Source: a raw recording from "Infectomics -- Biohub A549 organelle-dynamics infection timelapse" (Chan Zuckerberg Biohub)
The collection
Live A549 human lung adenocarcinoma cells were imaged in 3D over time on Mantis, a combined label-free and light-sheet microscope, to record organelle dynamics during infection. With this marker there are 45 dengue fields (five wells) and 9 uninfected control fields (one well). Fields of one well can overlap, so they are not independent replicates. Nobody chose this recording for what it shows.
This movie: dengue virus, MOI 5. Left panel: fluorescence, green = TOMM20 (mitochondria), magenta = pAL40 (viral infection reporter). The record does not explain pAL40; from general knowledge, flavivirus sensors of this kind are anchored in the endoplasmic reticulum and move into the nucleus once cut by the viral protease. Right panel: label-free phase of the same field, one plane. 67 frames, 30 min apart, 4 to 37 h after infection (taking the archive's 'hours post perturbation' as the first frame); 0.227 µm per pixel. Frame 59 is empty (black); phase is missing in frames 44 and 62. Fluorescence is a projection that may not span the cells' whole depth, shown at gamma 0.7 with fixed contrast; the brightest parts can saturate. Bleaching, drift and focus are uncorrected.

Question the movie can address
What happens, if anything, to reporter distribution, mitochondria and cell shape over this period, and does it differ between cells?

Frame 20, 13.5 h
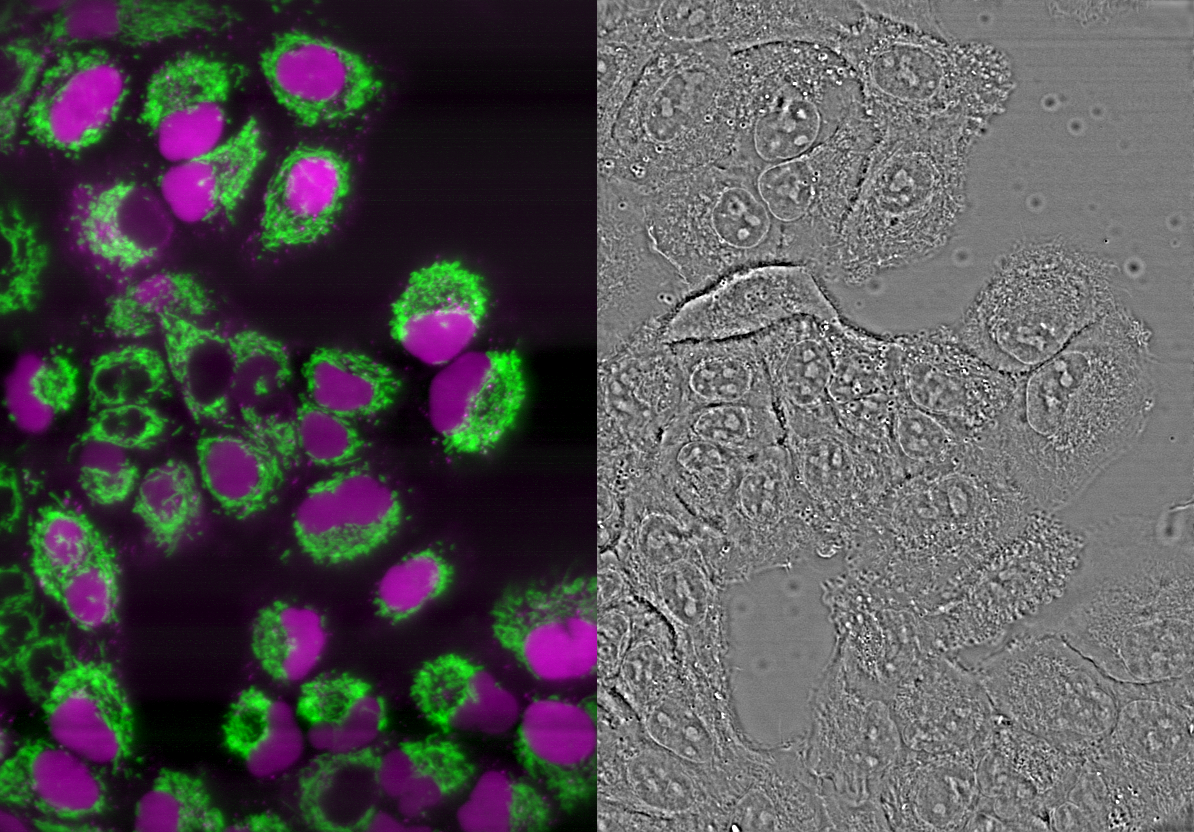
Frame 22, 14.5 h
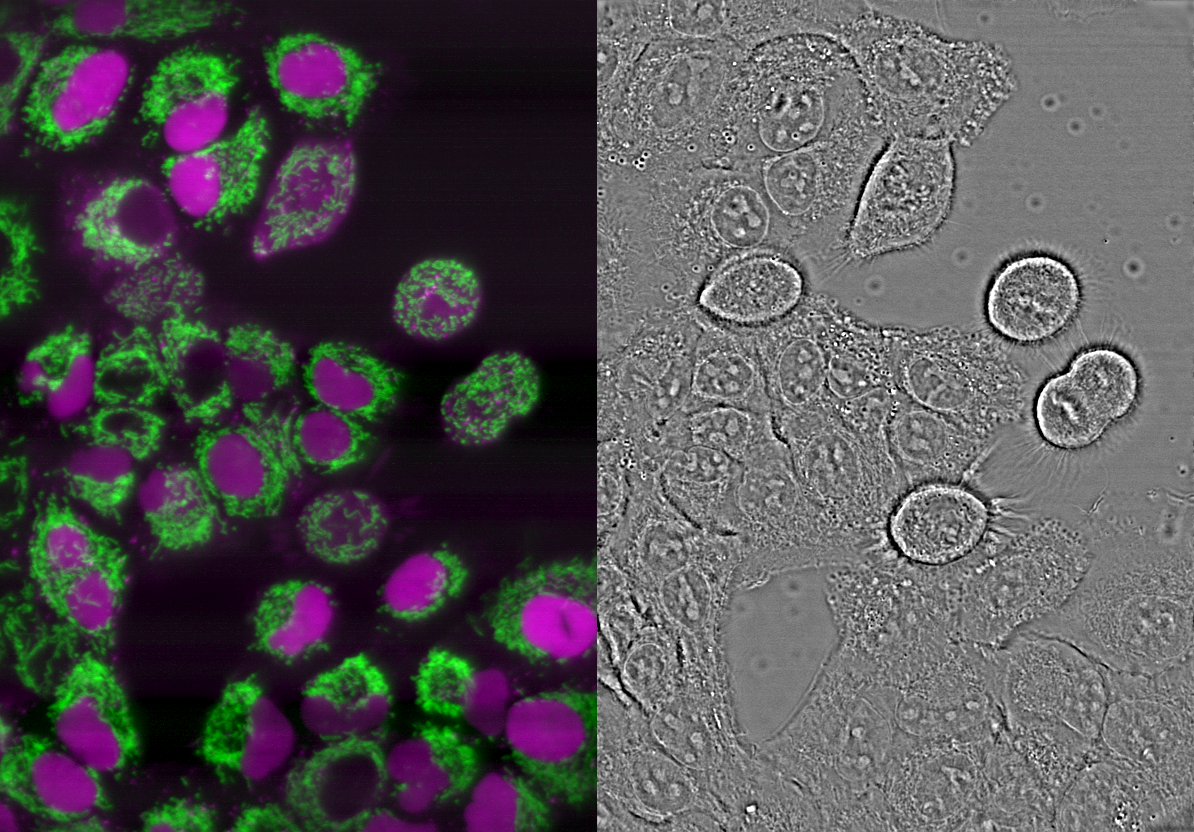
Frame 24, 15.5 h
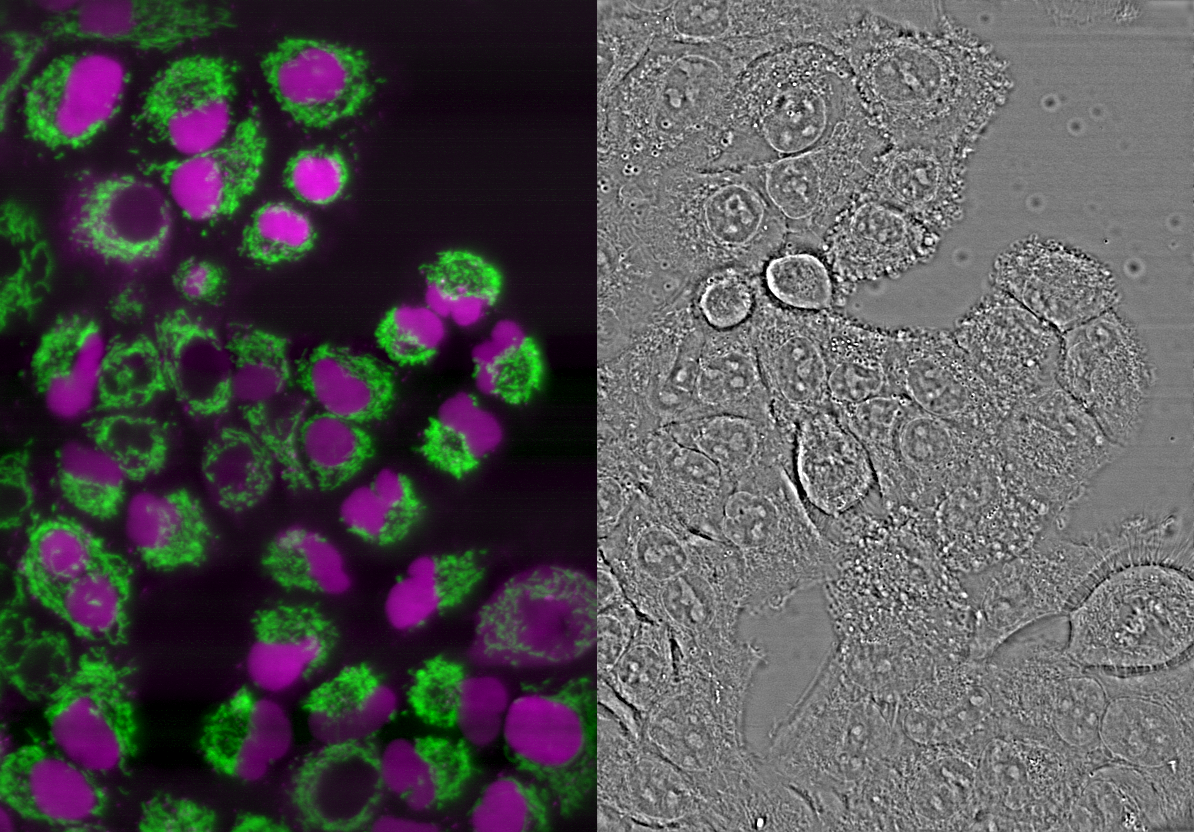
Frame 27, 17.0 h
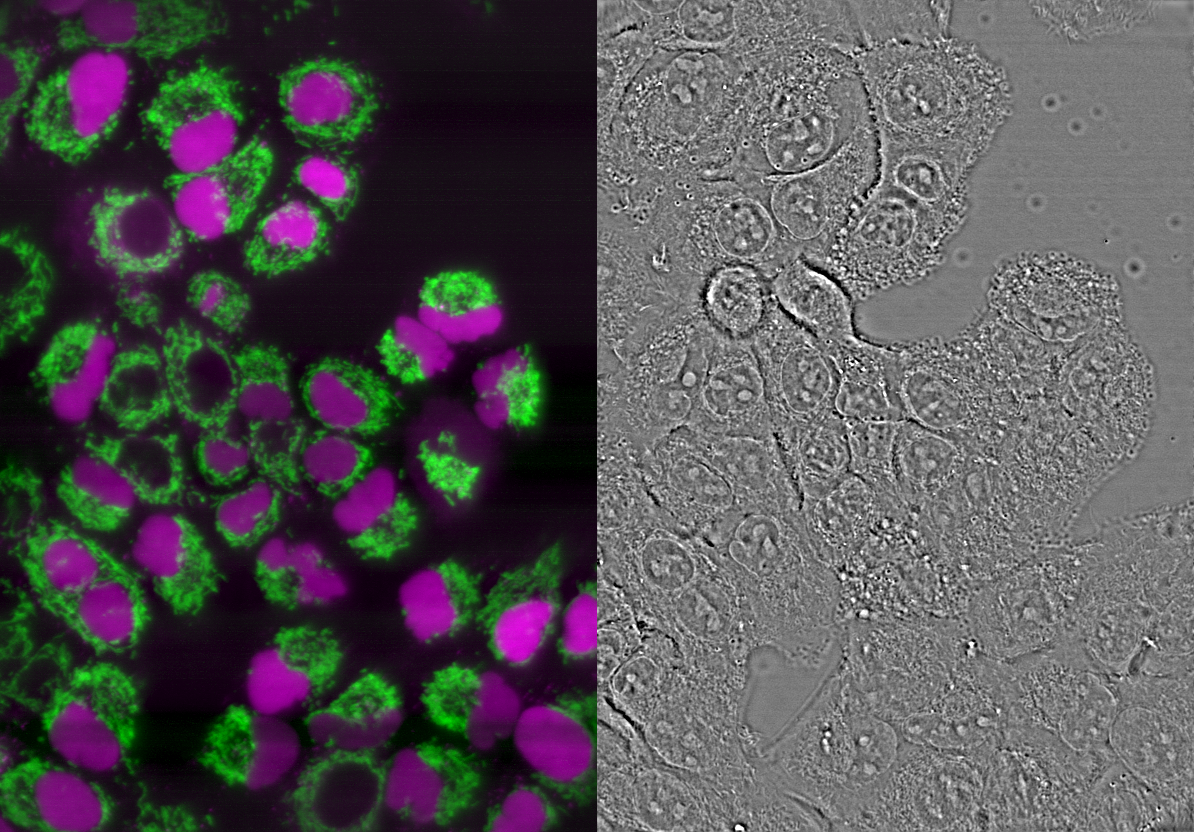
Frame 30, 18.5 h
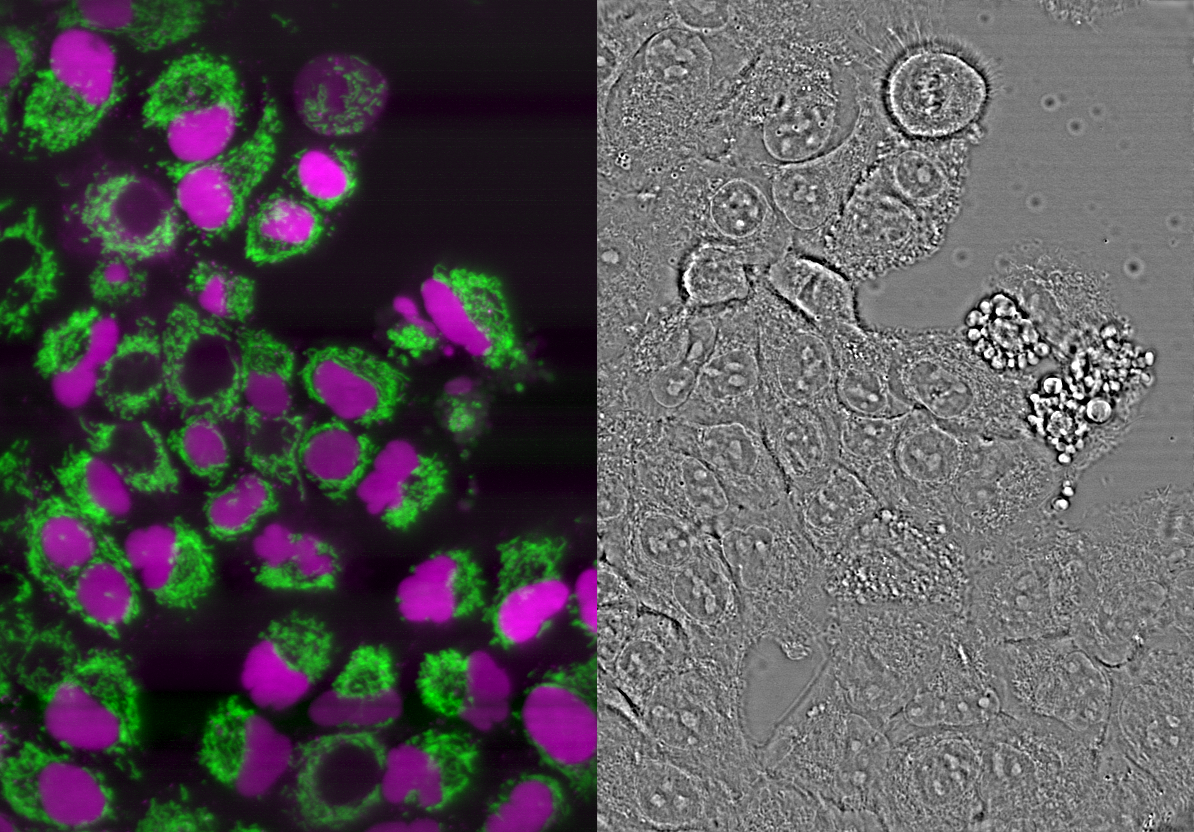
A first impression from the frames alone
Nuclear reporter leaks and refills within 30 min, followed by death in one cell and survival in another. Seen: soon after mitosis several bright daughters have lobed nuclei. One loses its nuclear fill at 17.0 h, regains it at 17.5 h and is blebbed by 18.0 h. The granular responder loses and regains its fill between 17.5 and 18.5 h and survives to 37 h. Rupture followed by repair is the likely reading (inference). The soluble cleaved reporter would then act as an unplanned nuclear-integrity sensor. Rupture exposes chromatin to cGAS, while dengue is known from other work to antagonise cGAS-STING, so what ruptured infected cells sense is an open question.

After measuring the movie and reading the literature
Nuclear contents briefly spill, then return, after division
In three dengue-infected lung cancer cells, nuclei that were lobed after a recent division spilled a fluorescent reporter into the flat cell and regained it within 30 minutes; two of the three lived on (one after spilling three times) and one died within the hour.

What cannot be tested comes first: no envelope, lamin or chromatin marker, and no usable mock, since the uncut control reporter stays outside the nucleus. Rupture, repair and any viral role are inference.

Seen: once dengue protease cuts the reporter it gathers in the nucleus, and so shows whether the nucleus is closed. In 5 events, in 3 cells of 2 of 5 dengue fields, that closure is lost and regained between neighbouring frames. The lower free-edge daughter, born at 14.5-15 h, spills at 17.0 h, is refilled at 17.5 h and blebs at 18.0 h. The granular cell, a daughter of a metaphase seen at 14.5 h, spills at 18.0 h, is refilled at 18.5 h and is present at 37 h. In well B4 one daughter with a multilobed nucleus spills at frames 14, 20 and 28 and is present at the end.

In the granular cell nuclear reporter goes 0.337, 0.157, 0.382 while cytoplasm goes 0.050, 0.094, 0.063; the lower daughter behaves alike. Mitochondria stay sharp and neighbouring nuclei do not dim. Phase shows flat cells, so this is not mitosis. Against full retention, regional totals dip to about 83% and 77%, and in B4, where neighbours enter the region, to 63-75%; the first B4 event barely changes the ratio there. The regions are smaller than the spread cells, which may explain it.

Envelope rupture with resealing is the best reading, about 80%; a reversible pore or import defect is the main rival. All 3 cells were lobed daughters of divisions seen in the movies, but other lobed daughters showed no spill, so lobing is not sufficient, and no rate was measured. Spilling does not fix fate: 2 of 3 refilled cells persist and 1 dies. A third edge daughter spills as it starts to bleb, and another dies with no spill caught. I recognised none in A4, B2 or B3, but a 30 min interval and a coarse scan miss short or partial leaks.

Repeated spontaneous rupture is known without virus (PMC8657813, PMC4962089, abstracts only). The nearest paper opened films a similar dengue sensor, without rupture in the passages read (PMC9640912); another reports altered nucleoporins in dengue infection (PMC7354628). What remains new is the setting. The cGAS idea is speculation. An NLS marker in mock and infected cells, imaged every 1-2 min, would decide the viral role.

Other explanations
1. Focus, depth or projection loss: about 6%. For: totals in fixed regions dip. Against: cytoplasm nearly doubles as the nucleus halves, mitochondria stay sharp, neighbours do not dim.
2. Mitosis or abortive mitosis: about 2%. Against: flat in phase, no daughters after; recognised mitoses in the scan round up.
3. Reversible failure of the pore barrier or of import, without a membrane tear: about 12%. For: dengue is reported to alter nucleoporins (PMC7354628). Against: neighbours with bright reporter do not leak, recovery within 30 min. No marker separates this from rupture.
4. Early apoptosis: does not fit the granular or B4 cell, which persist to frame 67. About 50% for the third daughter's partial spill; possible for the lower daughter, which refilled before blebbing.
As to cause, within the rupture reading: ordinary A549 or light-induced fragility independent of dengue is not excluded; the control cannot report it.

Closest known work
Opened:
PMC9640912 (passages), nearest opened: dengue protease reporter released from the ER to the nucleus by an NLS, long live imaging, translocation from about 8 h. Same kind of sensor; the passages read do not mention rupture (the words rupture and leak were searched).
PMC7354628 (passages): dengue and Zika protease alters nucleoporins, with envelope changes by electron microscopy; cites Zika NS3-lamin association and nuclear extrusion sites. Fixed cells, no rupture and refill.
PMC12669966 (opened, no match for the words tried; abstract): NLS-GFP time-lapse of nuclear bleb rupture; cell lines differ in propensity. No virus.
Not opened, abstract only, and nearest for the phenomenon:
PMC8657813: transient interphase ruptures and ESCRT resealing; no virus.
PMC4962089: repetitive disruptions in lamin A/C-deficient cells followed with a shuttling fluorescent protein; same readout and repeats as the B4 cell, different cause.
PMC8928808: high curvature dilutes lamin-B and favours rupture; fits lobed nuclei.
What is left as new: only the setting, a cleaved flavivirus sensor showing spill and refill in 3 dengue-infected cells. No such record was found in these searches, which cover open papers by title and abstract only.

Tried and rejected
Two detectors for one-frame nuclear loss. The strict one recovers both main events. The looser one gave 205 candidates over five dengue movies (48, 46, 43, 45, 23); all those of main and B4, and those from frame 10 on in B2, A4 and B3, were looked at as small tiles. Most of the others were mitosis, motion, death or early non-nuclear signal; A4 frame 24 is a division. Partial, short or overlapped leaks can be missed, so counts are minima, and absence in A4, B2 and B3 is weak.
Artefacts: control A2 frame 14 gave many hits from a whole-frame dimming. The main frame 48 hit in the granular cell is lobe movement.
Projection: it may not span the depth and could lower totals, but by itself does not explain a reporter that fills the whole flat cell while mitochondria stay sharp. Temporal averaging is not applied in the movie as described; consecutive frames around the events differ, so they are not repeats. Gamma was inverted before measuring; compression and saturation remain, but event nuclei are well below saturation. The 30 min interval hides how long each nucleus was open.
Failed: the neighbour-masked total of the lower daughter.

